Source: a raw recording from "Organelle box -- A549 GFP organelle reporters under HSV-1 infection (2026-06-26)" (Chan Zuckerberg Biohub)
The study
Live A549 human lung adenocarcinoma cells, each well carrying one GFP-tagged organelle marker, are left uninfected or given mCherry-tagged herpes simplex virus 1 (HSV-1) at MOI 3 and imaged on a spinning-disk confocal.

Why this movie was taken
It is one of 32 infected fields (wells B1, C1) with this marker, alongside 9 uninfected fields (well A1); it was not chosen for what it shows and may be uneventful. Four panels show the same field: top left, GFP-tagged NPM1 (nucleolus marker), maximum projection that may not span the full cell depth; top right, label-free phase reconstructed from brightfield, one plane; bottom left, the virus's mCherry, which fills infected cells, one plane; bottom right, Hoechst (DNA), one plane. There are 7 frames, at 0, 3, 6, 9, 12, 15 and 18 h after virus was added; 0.352 µm per pixel. Fluorescence is reduced in size, with fixed contrast and gamma 0.7; the brightest parts can saturate. Bleaching, drift and focus are uncorrected. Cells can move, divide or detach unseen between frames.

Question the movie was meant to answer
Do the NPM1 signal, the DNA stain, cell shape and the viral mCherry signal change over 18 h after virus is added, and if so when and in which cells?

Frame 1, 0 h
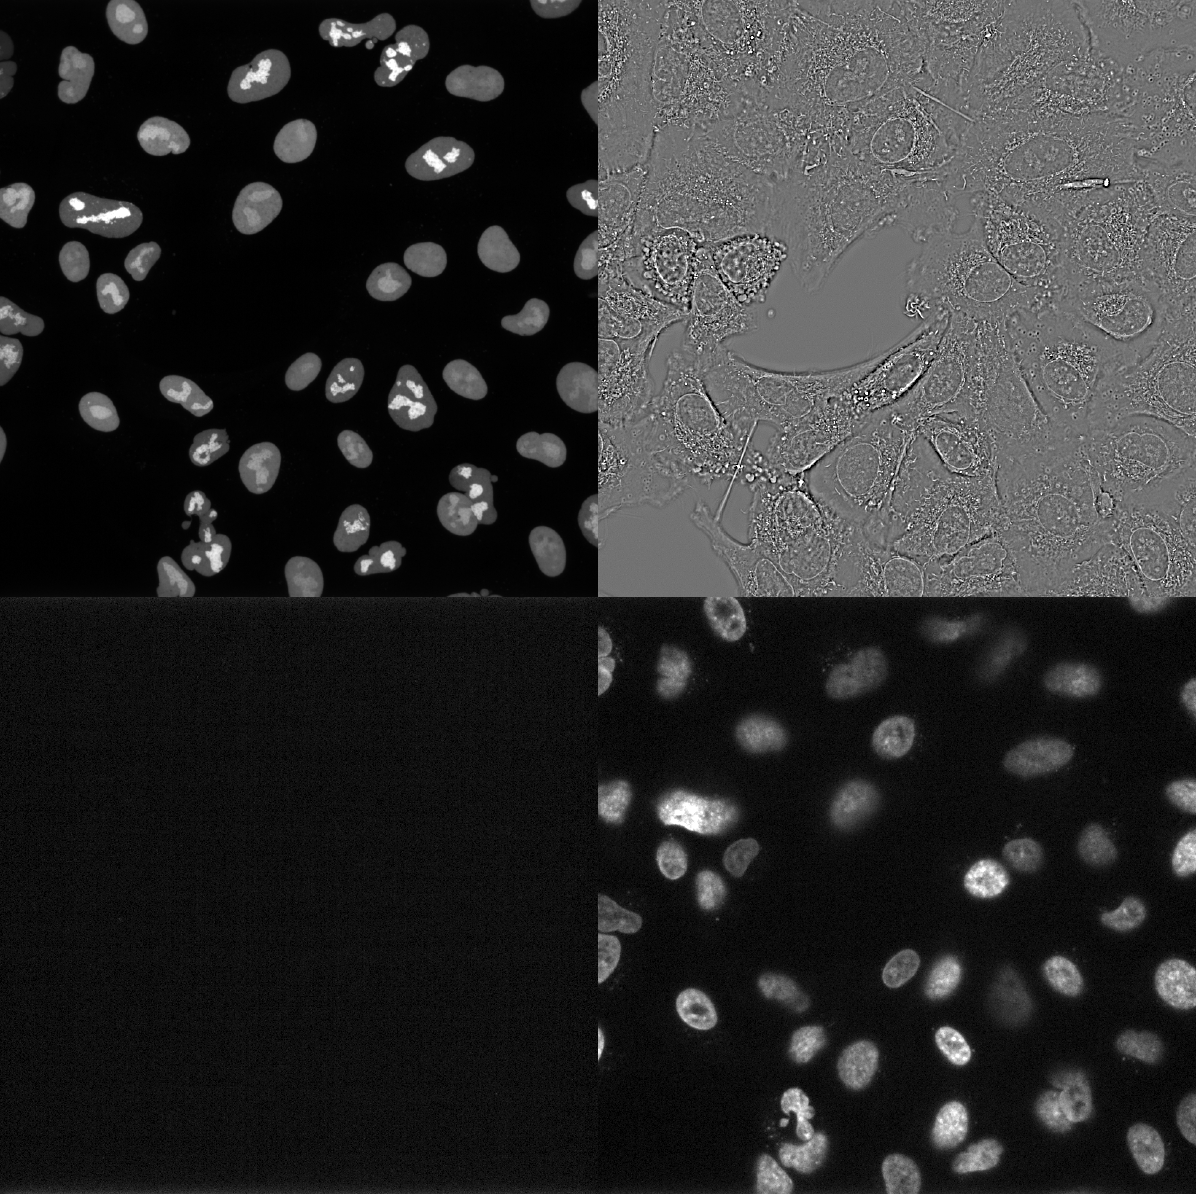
These A549 lung carcinoma cells are at the start of infection, with their nuclear organisation still reflecting the uninfected state. NPM1 concentrates in the granular outer region of the nucleolus, where it helps assemble ribosomal subunits, and it exchanges continually with a pool in the nucleoplasm. Here it marks irregular, often branched nucleoli over a dimmer nucleoplasmic signal. Nucleolar contrast differs greatly between cells: some have very bright nucleoli, while others look almost even, probably because tagged-protein expression and nucleolar activity vary. Weak contrast later will therefore not by itself indicate infection.

Most cells are flat and spread in a nearly continuous sheet with a few gaps, although two neighbours beside the central gap look more compact and granular. Several nuclei are lobed or accompanied by small satellite bodies that carry DNA, likely micronuclei from faulty divisions; these abnormalities precede any viral effect. Hoechst shows mottled chromatin with darker nucleolus-like areas in some nuclei, and the single plane leaves others blurred.

HSV-1 delivers its genome into the nucleus, and in other work its replication compartments push chromatin outward and disturb nucleoli. No mCherry is detectable yet, as expected before viral gene expression; its absence does not tell us which cells have taken up virus.

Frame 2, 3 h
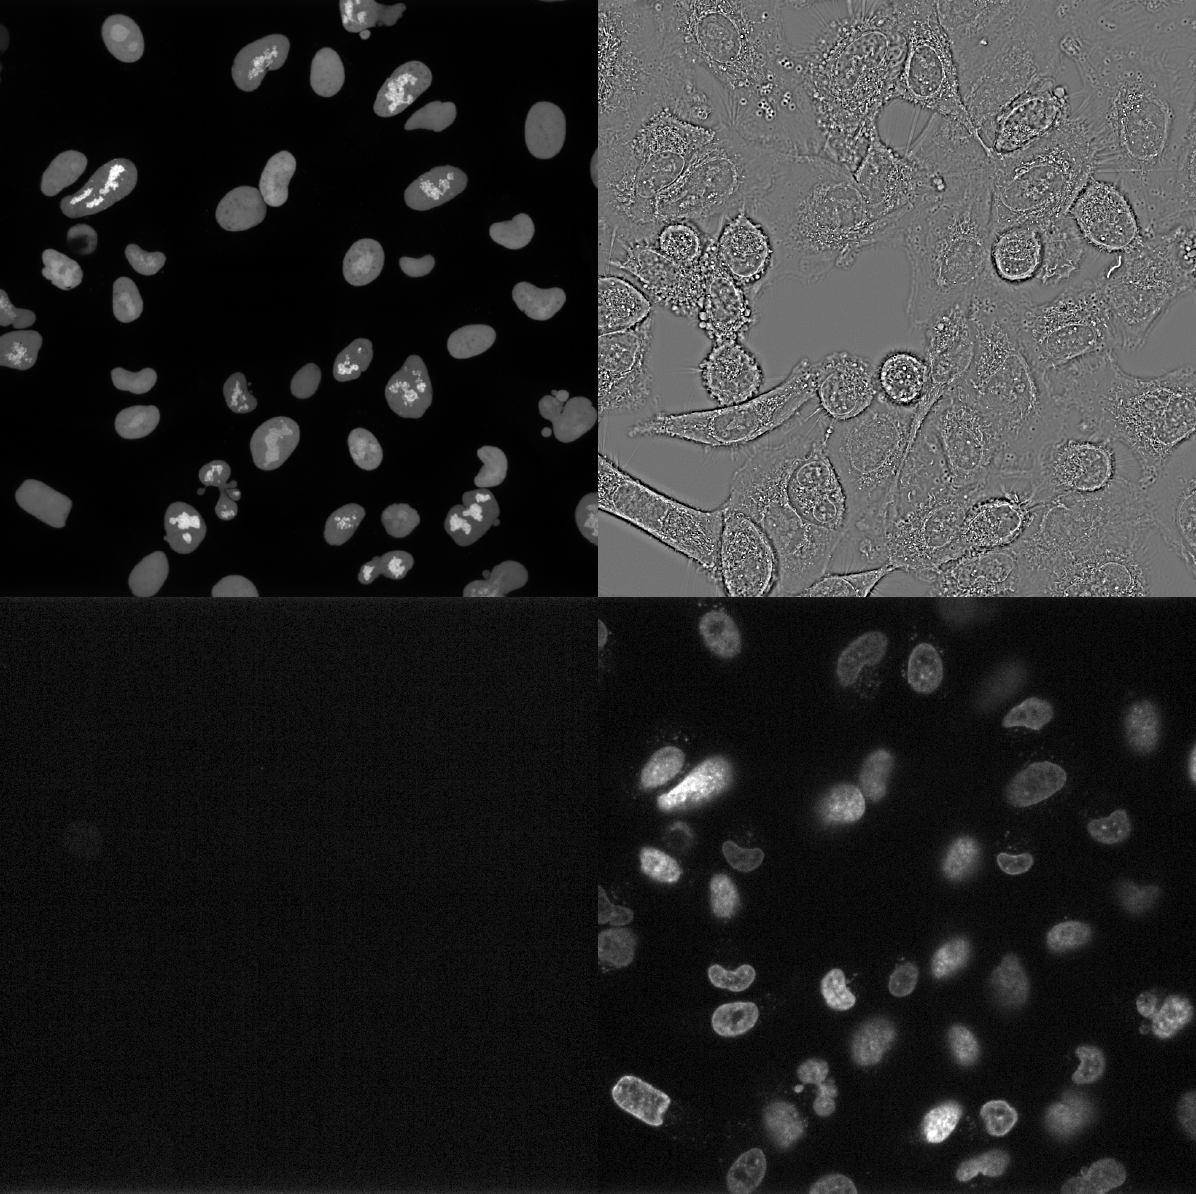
The infected sheet is beginning to contract, and nucleolar organisation is loosening in some cells before viral mCherry is widespread. Several cells, especially around the widened central gap, have retracted and rounded, probably through weakened adhesion and cytoskeletal remodelling. Several nuclei are now kidney-shaped, perhaps deformed as their cells contract.

In the large pear-shaped nucleus and some neighbours, compact NPM1-rich nucleoli have become clusters of small beads, while other nuclei keep coarse nucleoli or look nearly even. Fragmentation suggests disrupted ribosome production and fits early HSV-1 effects known from other work, but stress could do the same. Hoechst outlines the rim of some indented nuclei and one blocky one, compatible with chromatin moving outward, though focus also varies.

One small rounded cell left of the gap shows faint, uniform mCherry, with dim NPM1 surrounding a dark area and little DNA signal. It may be expressing virus early, but a damaged, autofluorescent cell is also possible. Elsewhere, missing mCherry does not rule out infection.

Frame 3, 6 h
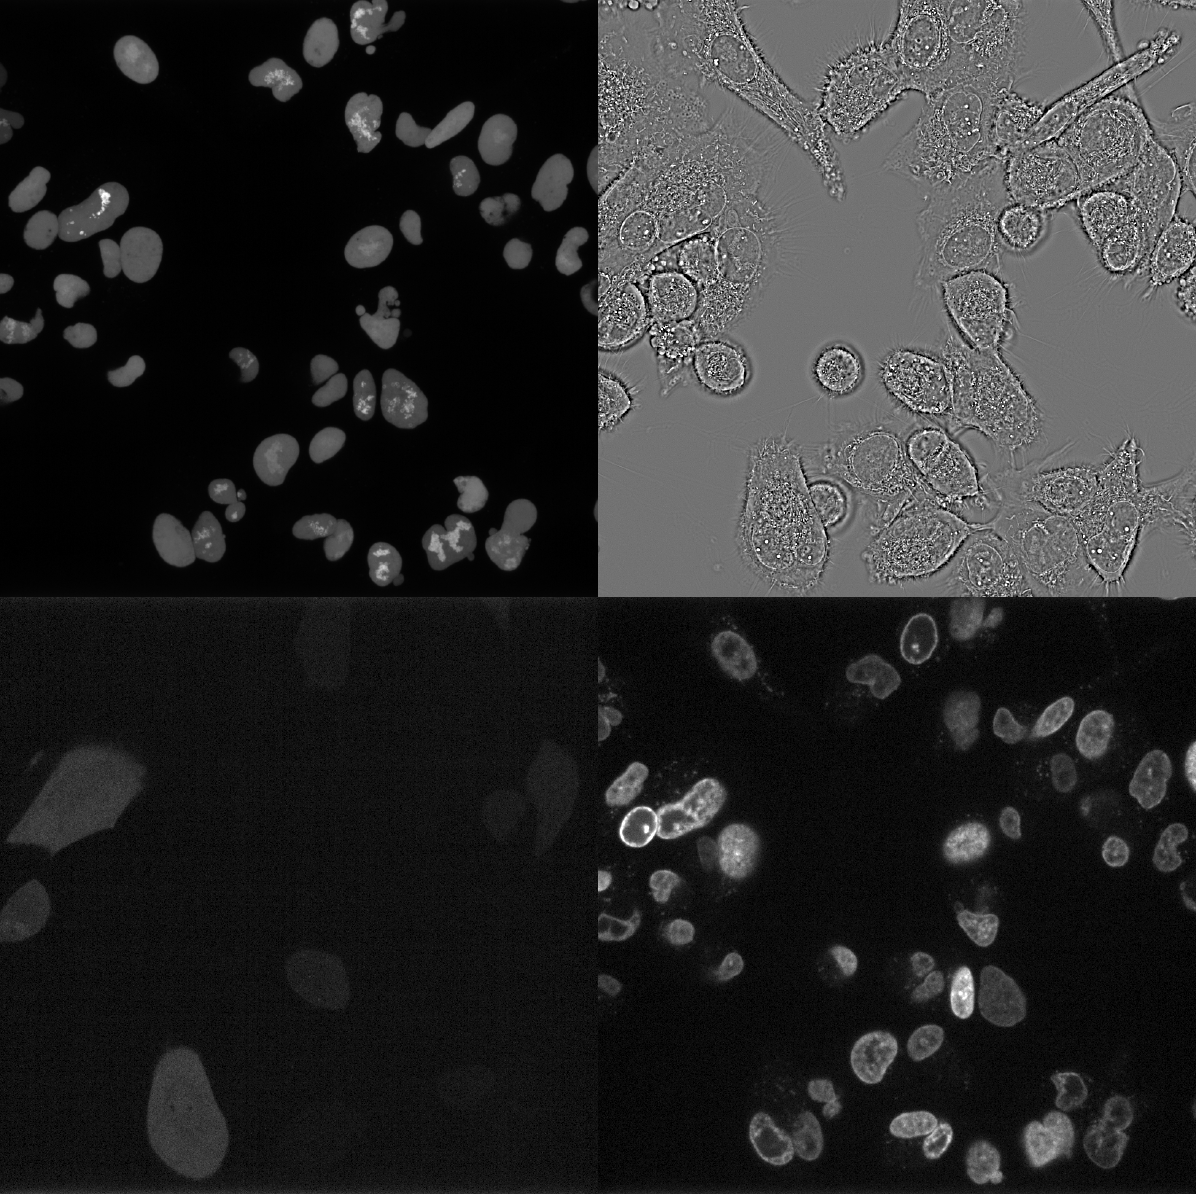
Viral gene expression is now visible in part of the culture, and nuclear reorganisation accompanies it. About ten cells carry diffuse mCherry, some barely above background and two large cells on the left brightest, so infection is advancing unevenly despite a shared start. Chromatin now outlines the rim around a darker interior in the smaller nucleus of the upper bright cell, in one nucleus of the lower bright cell and in a faintly positive cell at the top, where one bright spot remains inside and NPM1 is nearly even. This pattern fits viral replication compartments displacing host chromatin, although no marker shows those compartments directly. Its presence in both the brightest and a faint cell suggests that nuclear remodelling does not wait for strong reporter expression.

NPM1 is also leaving nucleoli. The long nucleus of the upper bright cell keeps one shortened bright piece and a few specks, and the pear-shaped nucleus has sparser, dimmer beads without clear mCherry. Probably nucleolar breakdown can precede detectable reporter, though two nuclei at the bottom keep coarse nucleoli.

Cell contraction has split the sheet into islands with trailing processes, and cell-free area has risen from about 12% to 31%. The faint rounded cell from 3 h cannot be followed, so its infection remains unproven.

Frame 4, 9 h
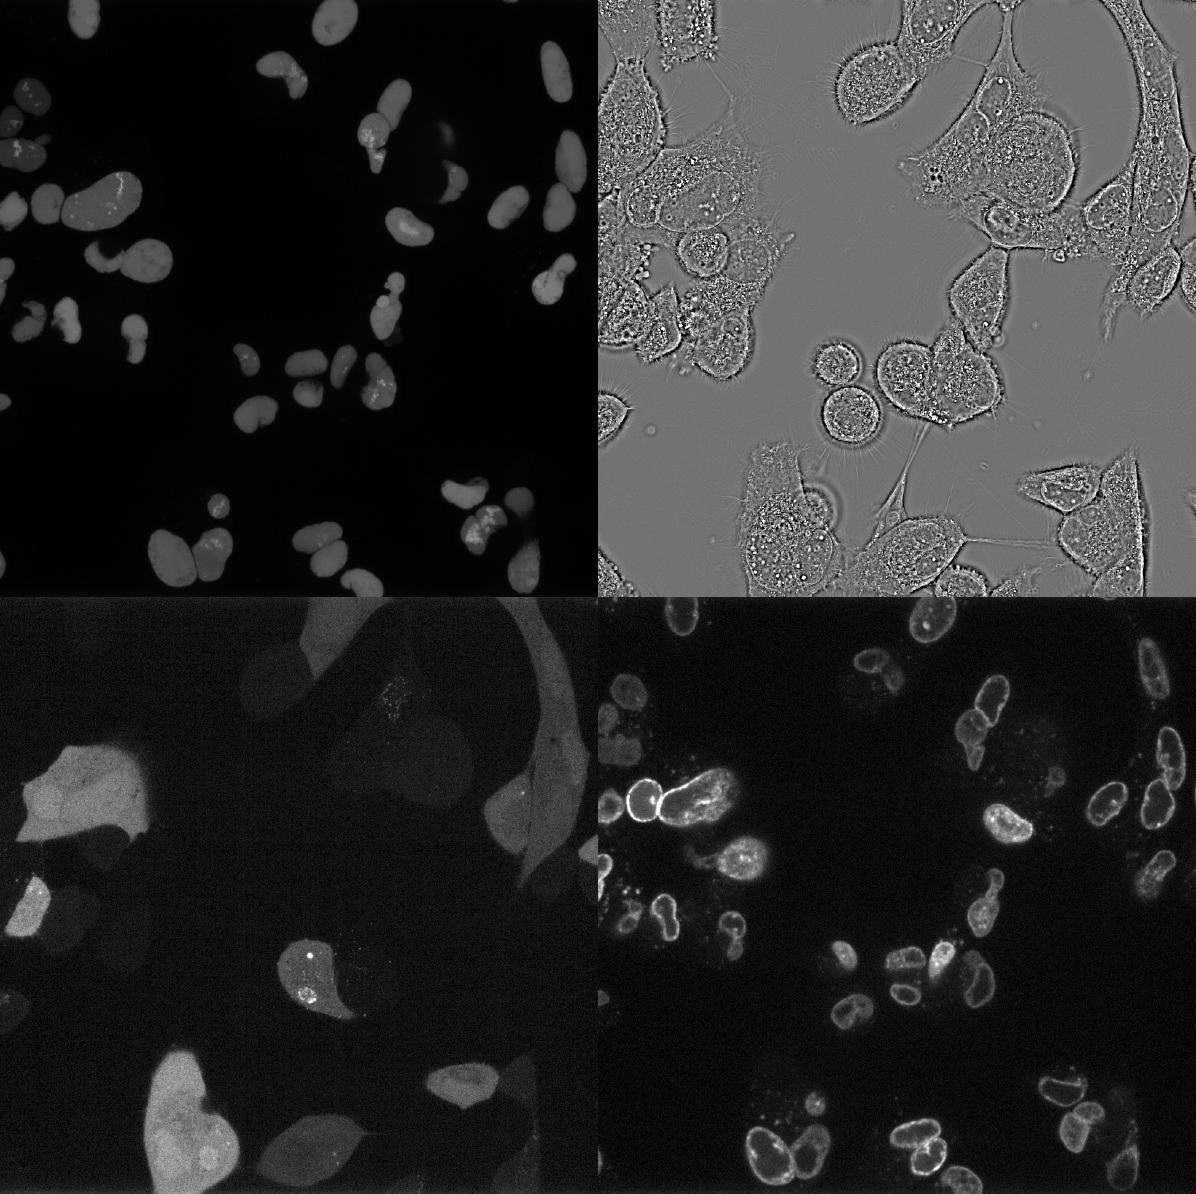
Infection has moved into broad viral expression across the field. mCherry has brightened in the two large cells on the left and now reaches many others, including the long cell on the right and several at the bottom, though neighbours still differ widely.

Host chromatin is reorganising with it. Many nuclei, including those in the long cell, now show Hoechst rims around dark interiors, consistent with expanding replication compartments pushing chromatin outward. NPM1 is nearly even in most of these nuclei, and the long nucleus on the left has reduced its bright piece to a thin strand and specks. Loss is not tightly tied to reporter level: the bright cell at bottom left keeps NPM1 clusters in one of two adjacent nuclei. A weakly positive or negative cell at lower right retains coarse nucleoli, suggesting slower or absent infection.

One central cell has bright mCherry bodies inside both of its nuclei, within the Hoechst rims: a round focus in one and a larger lumpy mass in the other. Viral protein is therefore probably gathering in the space vacated by chromatin, in replication compartments or protein aggregates, rather than in cytoplasmic vesicles. Rounding and retraction continue, probably as adhesion and cytoskeleton weaken.

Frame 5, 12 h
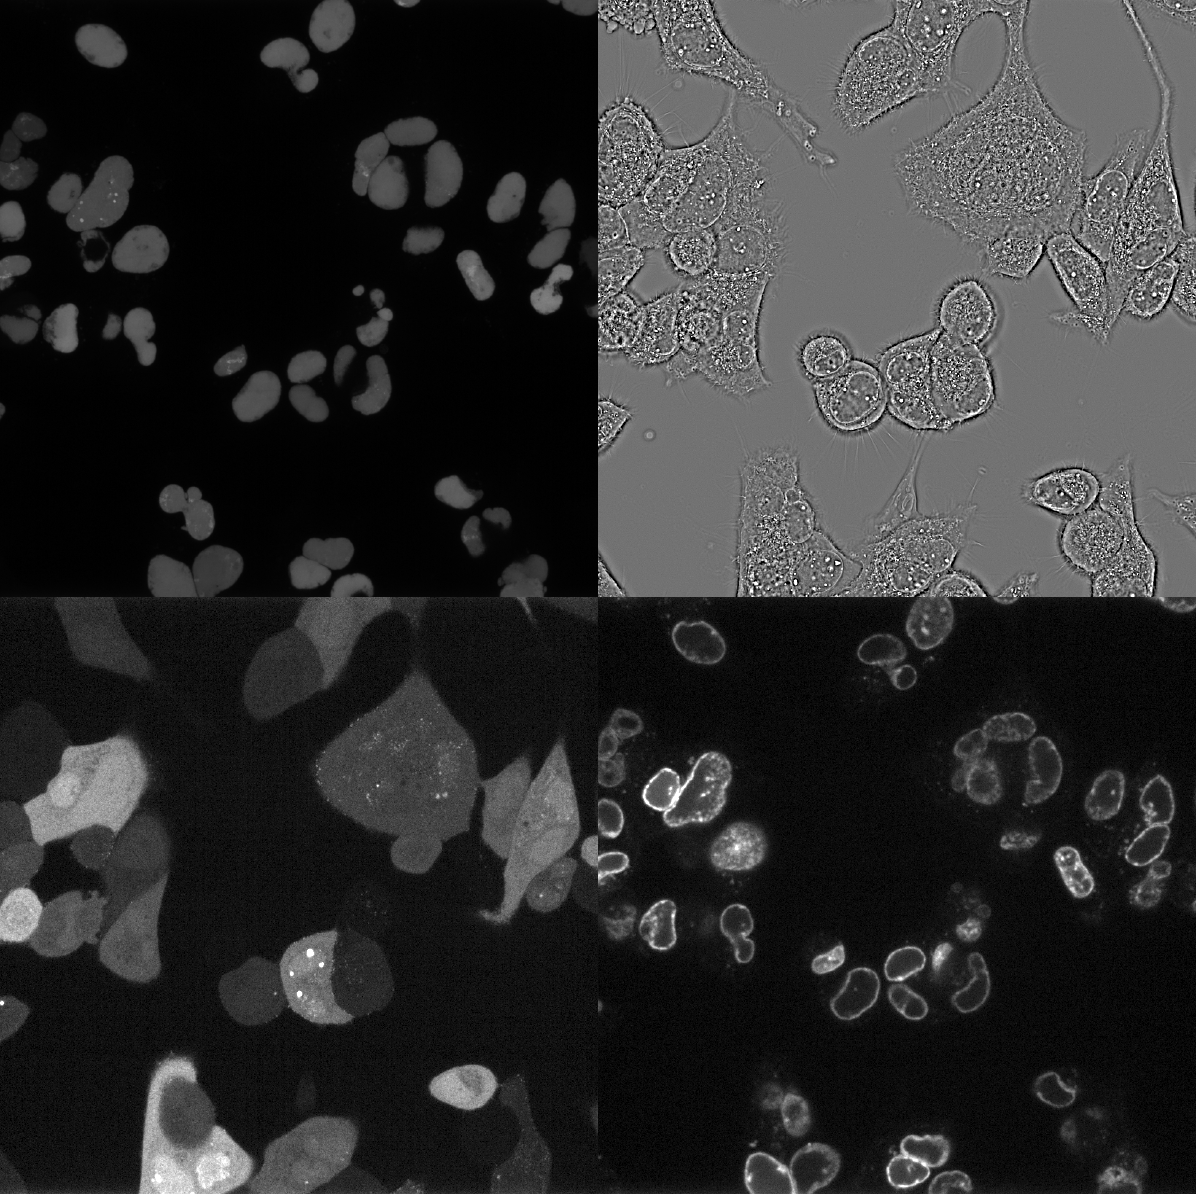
Infection has become nearly culture-wide, with late entrants catching up. mCherry now shows in many formerly dark cells of the left cluster and rises across the large upper group, while early cells continue to brighten, some with stronger signal over their nuclei. Unequal starts or viral genome doses probably explain the spread.

Nucleolar dispersal is almost complete. NPM1 has evened out in the bottom-left nucleus that kept clusters at 9 h, and the coarse nucleoli at lower right have shrunk to faint remnants. Hoechst rims around dark interiors are now common. One cell right of centre, with little mCherry, still keeps bright NPM1 patches and mottled DNA, so it appears to lag.

The upper group now shares one smooth outline and fairly even mCherry around about four nuclei. HSV-1 glycoproteins can fuse cells, but re-spreading or an already multinucleate cell could look similar. Its fine puncta lie in the cytoplasm and at the edge, whereas its larger foci, like those in the central cell, lie inside nuclei and suggest viral protein gathering there. At bottom left, a cell with lobed nuclei now sits over or within the bright cell as an oval holding about a quarter of its mCherry, so their contents have not mixed.

Contraction is not uniform: some left-cluster cells have spread again, while one there has begun to bud small mCherry-filled blebs.

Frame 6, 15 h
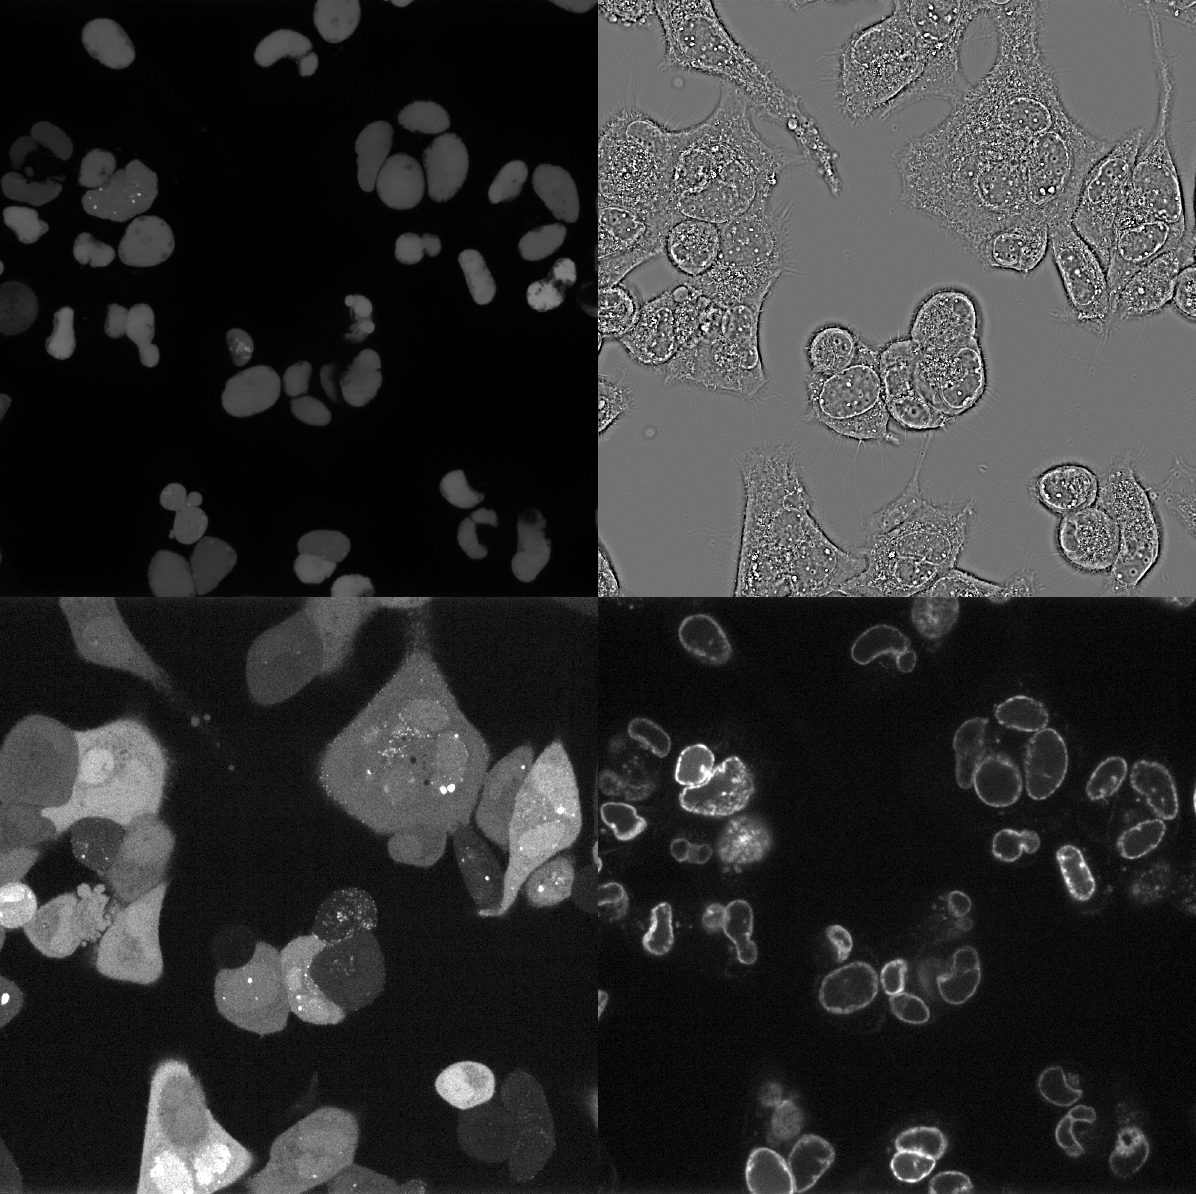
Infection is moving into a late phase in which mCherry collects into discrete foci as well as filling cells, and a first nucleus has lost hold of its NPM1. In a rounded, strongly mCherry-positive cell at the left edge, NPM1 has fallen to less than half its earlier nuclear level and now fills the whole cell, while Hoechst still draws a nuclear rim. The envelope may have become leaky, or transport may have changed.

In the upper multinucleate group, fine cytoplasmic puncta have thickened into a cluster between the nuclei, and larger foci inside a nucleus have brightened. New intranuclear foci appear in the lower-left cell of the central cluster as its diffuse signal rises sharply, while the cluster's upper-right cell is full of cytoplasmic puncta with little diffuse signal. The two patterns probably differ in kind: nuclear bodies suggest viral protein assemblies, whereas cytoplasmic puncta could be Golgi-like, endosomal or autophagic compartments.

The lagging cell right of centre has caught up: its NPM1 patches have evened out and its DNA now forms a rim, despite weak mCherry. A small central nucleus still keeps NPM1 strands, and the long left nucleus a few specks.

The blebs on one left-cluster cell have grown into rounded, mCherry-filled buds, suggesting cortical weakening or early death, although it still retains the protein. Sharp mCherry differences between touching neighbours argue against widespread fusion.

